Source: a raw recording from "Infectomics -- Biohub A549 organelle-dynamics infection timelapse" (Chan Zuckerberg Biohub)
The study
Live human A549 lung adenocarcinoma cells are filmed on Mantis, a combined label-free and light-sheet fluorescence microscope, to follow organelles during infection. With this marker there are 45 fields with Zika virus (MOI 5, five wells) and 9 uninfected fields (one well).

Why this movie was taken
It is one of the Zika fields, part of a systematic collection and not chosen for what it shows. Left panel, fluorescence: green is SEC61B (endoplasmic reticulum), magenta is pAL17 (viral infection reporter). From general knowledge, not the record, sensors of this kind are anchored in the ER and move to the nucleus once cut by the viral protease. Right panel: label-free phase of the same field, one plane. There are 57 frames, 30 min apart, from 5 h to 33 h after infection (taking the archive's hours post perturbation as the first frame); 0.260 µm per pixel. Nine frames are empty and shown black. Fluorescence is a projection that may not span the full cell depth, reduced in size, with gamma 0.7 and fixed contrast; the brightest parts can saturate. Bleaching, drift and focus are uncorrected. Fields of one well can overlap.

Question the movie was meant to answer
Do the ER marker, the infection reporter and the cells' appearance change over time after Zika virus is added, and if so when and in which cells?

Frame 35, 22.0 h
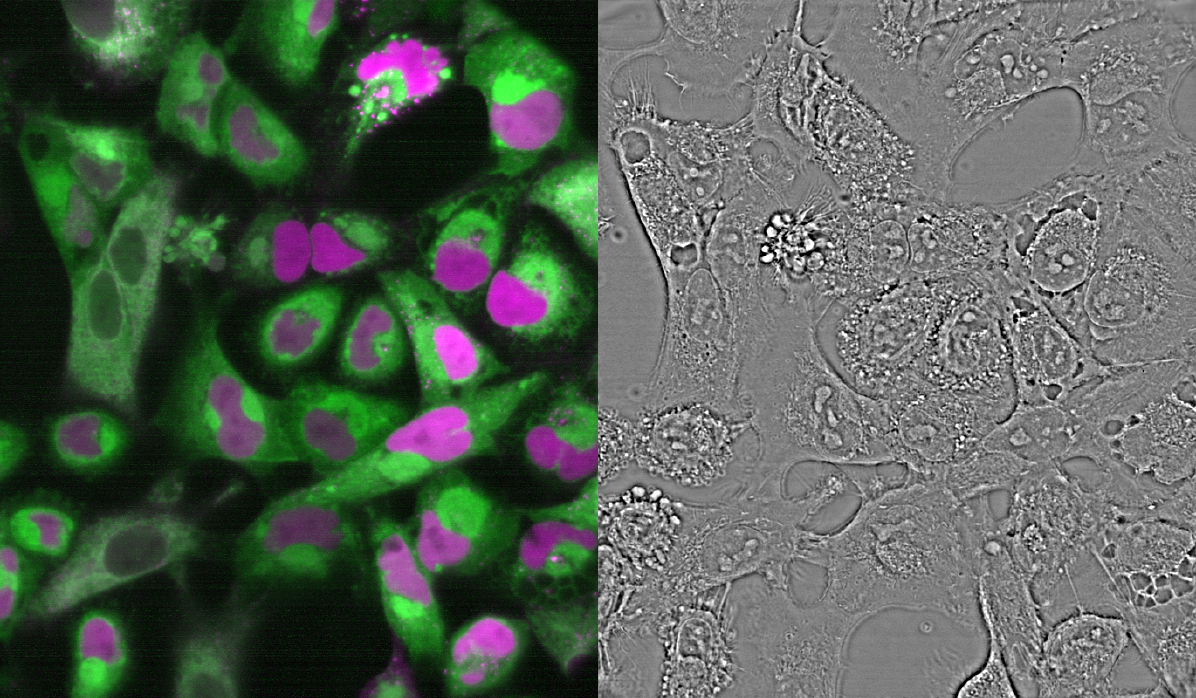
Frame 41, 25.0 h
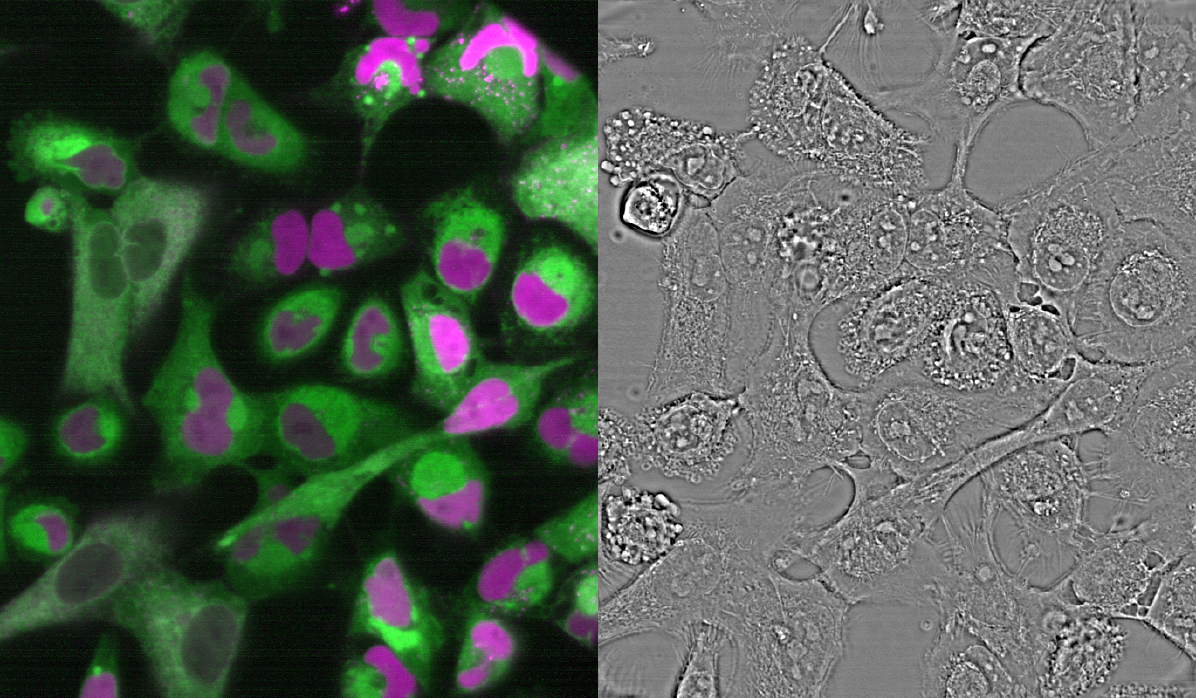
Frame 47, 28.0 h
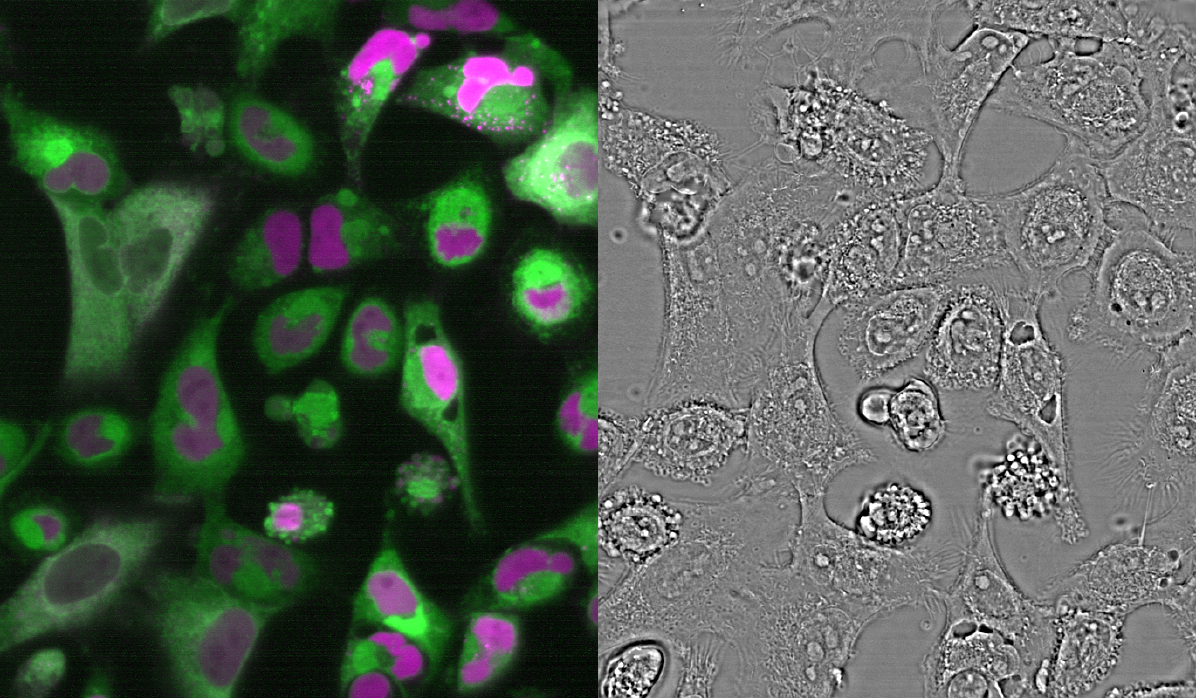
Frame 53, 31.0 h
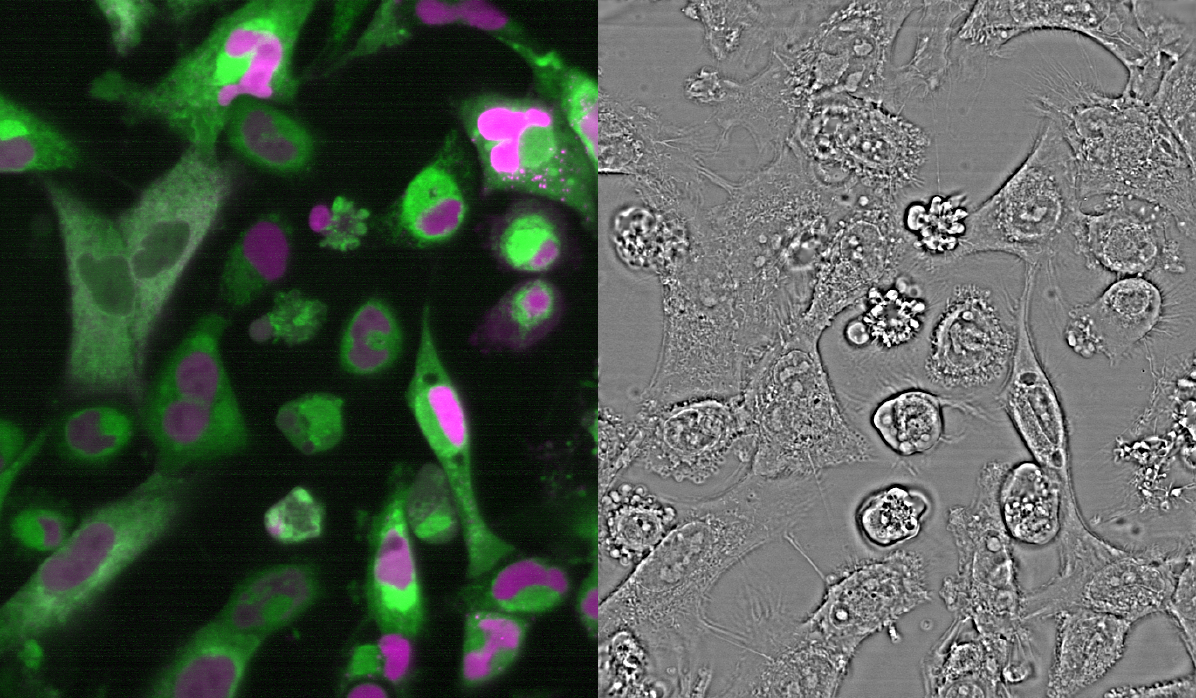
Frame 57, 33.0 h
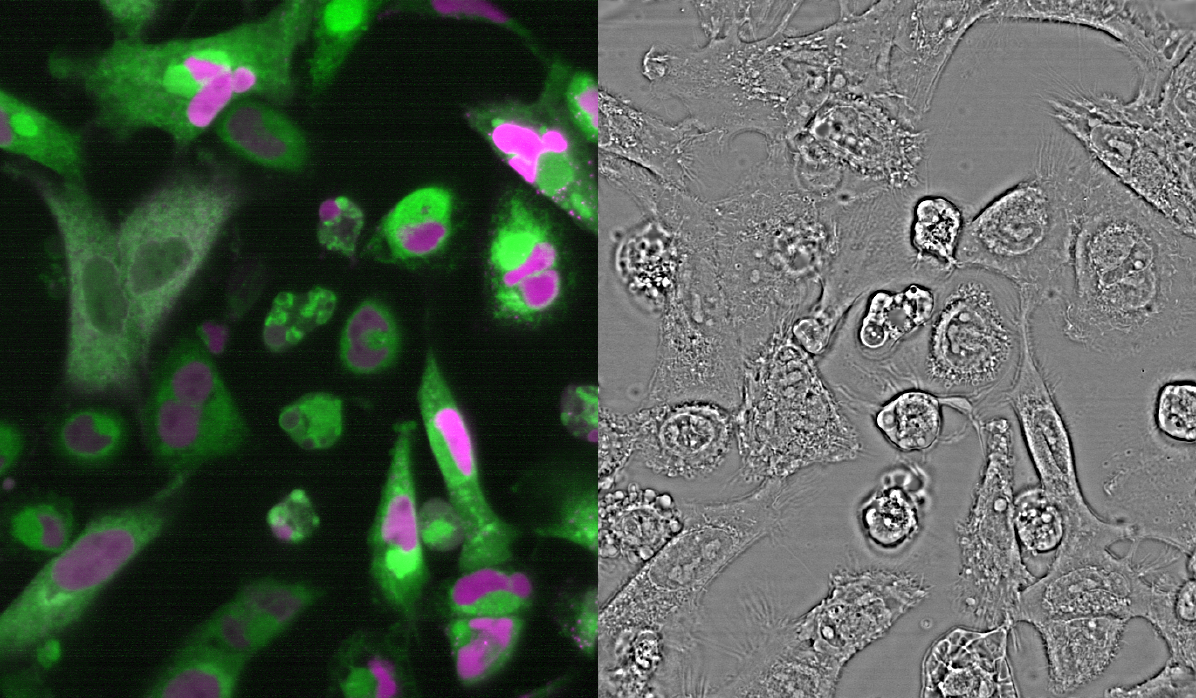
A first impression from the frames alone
A dense ER mass persists through mitosis and passes mainly to one daughter. Seen: at 29.5 h the cell is rounded and its nuclear reporter has spread into the cytoplasm, which fits envelope breakdown, yet a bright compact SEC61B mass remains at one side. At 30.5-31 h two cell bodies are present and the mass lies mostly in the upper one; the lower one has much less dense SEC61B. Established: mitotic ER is normally redistributed and shared between daughters. Inference: virus-remodelled ER may resist mitotic dispersal, so that one daughter inherits more of the replication compartment. The viral content of the mass is not shown.

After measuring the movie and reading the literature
Zika-associated ER clump goes mainly to one daughter
In six of six scored divisions of Zika-infected cells that already held a dense clump of endoplasmic reticulum, the clump was seen mostly in one daughter afterwards, most clearly in one cell followed at every frame, while eight uninfected divisions, which had no such clump, gave daughters of similar ER density.

The decisive tests could not be run: there is no full-depth volume, no label for viral protein, RNA or centrosome, and no uninfected dividing cell with a comparable ER clump. What follows concerns the ER marker only.

Dividing cells normally share their ER. In the cell the first reader picked, a dense clump beside the nucleus did not disperse. It is present before division; at 29.5-30 h the cell is round and the reporter fills it, yet the clump remains one body. At 30.5 h there are two cell bodies with the clump in the upper one. At 31 h that daughter has 71% of projected SEC61B on 42% of the area and is 3.5 times denser than its sister, with 1538 dense pixels against 169. The freely spread reporter differs only 1.19-fold, so imaged depth alone is unlikely to explain this cell. The sister gains a small dense patch over 1.5 h.

I scored five more infected divisions with a clump: one in this field, one in A3, three in B3. In 6 of 6 the clump lay mostly in one daughter, with density ratios of 1.38-3.5. Eight uninfected divisions gave 1.00-1.24, but none had a clump, so they show normal sharing and not that infection is the cause. B4 gave no case.

Several measurements weaken the general claim. The total SEC61B share overlaps controls in three of six. The A3 ratio equals that of two infected divisions without a clump (1.37, 1.39). In A3 the clump vanishes for two frames and returns, so it may have left the imaged depth or briefly dispersed. The reporter is skewed too in two other cases. One B3 sister is cut by the image edge. At frame 52 of the target the relative dense-pixel count is nearly equal. Outlines were unblinded and hand-drawn, three cases share a field, and all controls share a well, so p=0.0007 is only a guide. The projection could have produced part of the skew in the weaker cases; it is unlikely to have produced the target's.

What the clump contains is untested. In A549, clustered Zika replication vesicles are aggresome-like at the microtubule-organizing centre (PMC13288479), and protein aggresomes are known to pass to one daughter (PMC1750924). Those findings predict this pattern. What is left as new is following a Zika-associated ER mass through division; I found no paper doing so, though one supplementary figure of mitotic Zika cells could not be checked (PMC8699624). The record has no paper.

The observation is confirmed. Resistance to mitotic dispersal is supported in one cell and suggested in five. Unequal inheritance of replication compartment is inference. Staining NS3 or dsRNA with a centrosome marker in tracked, full-depth pairs would decide it.

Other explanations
1. Projection/section depth: one daughter imaged through denser ER. The projection may not span the cell, so absolute shares are unsafe. Against, for the target: SEC61B ratio 3.5 vs reporter 1.19, and the same body visible at frames 47-57. For: A3 mass vanishes and returns; reporter also skewed in main f15 and B3 f36. About 7% for the target, 20-30% for those three.
2. Ordinary unequal ER partition. Against: uninfected density ratios 1.00-1.24. For: total shares overlap in three of six, and no-mass infected divisions reach 1.39. About 5% for the target; about 25% for A3.
3. Organised smooth ER or aggregate from overexpressed SEC61B or the ER-anchored sensor. Against: no comparable mass noticed in sampled frames (16 of 57) of two uninfected movies; masses also in Zika-well cells with little reporter signal. Infection could still trigger one. About 20% as nature of the mass.
4. Mass disperses and re-forms first in one daughter. Open in A3; against in the target (visible every frame). About 5% for the target, about 40% for A3.
5. Not a division. Against: reporter release, rounding, two bodies, two nuclei regaining reporter. <2%.

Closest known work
NEAREST, PMC13288479 (opened at keyword passages): WNV/ZIKV replication vesicles cluster asymmetrically at the MTOC in A549 and neural progenitors, aggresome-like, vimentin-caged. Same virus and cell line; the passages do not track the cluster through division.
PMC1750924 (opened at passages): polyglutamine aggresomes persist in mitosis at one spindle pole and go to one daughter, with time-lapse. Same inheritance pattern; not ER, not viral.
PMC8699624 (opened at passages): Zika compacts ER into a centrosome-associated viroplasm; the few mitotic cells appear to have normal spindles and cytokinesis. Passages do not say how the viroplasm is shared; its Figure S1a could bear on this and was not viewable.
PMC7708840 (opened at passages): dense dsRNA-positive ER in Zika cells; no mitosis passage returned.
PMC9640912 (opened at passages): live ER plus protease reporter in dengue; no passage on mitosis or daughters.
PMC10754076 (abstract only): live ER clusters merging into a main replication compartment. PMC13337110 (abstract only): normal symmetric mitotic ER inheritance.
LEFT AS NEW: live tracking of a Zika-associated ER mass through division into one daughter. The principle (aggresome inheritance) is known.

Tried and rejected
Watershed splitting of daughters failed on several pairs (one label swallowed both cells in A3 and two control pairs); hand outlines replaced it. A3 f37 (1.78) was dropped because the sister outline is truncated; f36 used. Target f52 (ratio 3.07, dense px 1583 vs 1354) was dropped for f53. Some rectangular outlines cut cell margins. The disappearance detector gave 191 infected candidates, filtered to 26 and read by eye; most were movement or death, and it misses divisions, so no frequency is given; it may favour conspicuous cells. An edge-clipped A3 division (f18-20), an edge-clipped main one (f15-17), an unmassed B4 division (f22-23, near x=46) and one infected B3 division (f22-24) were seen but not scored. Fate: the A3 mass daughter breaks up at f44, about 4 h later; n=1, no claim.

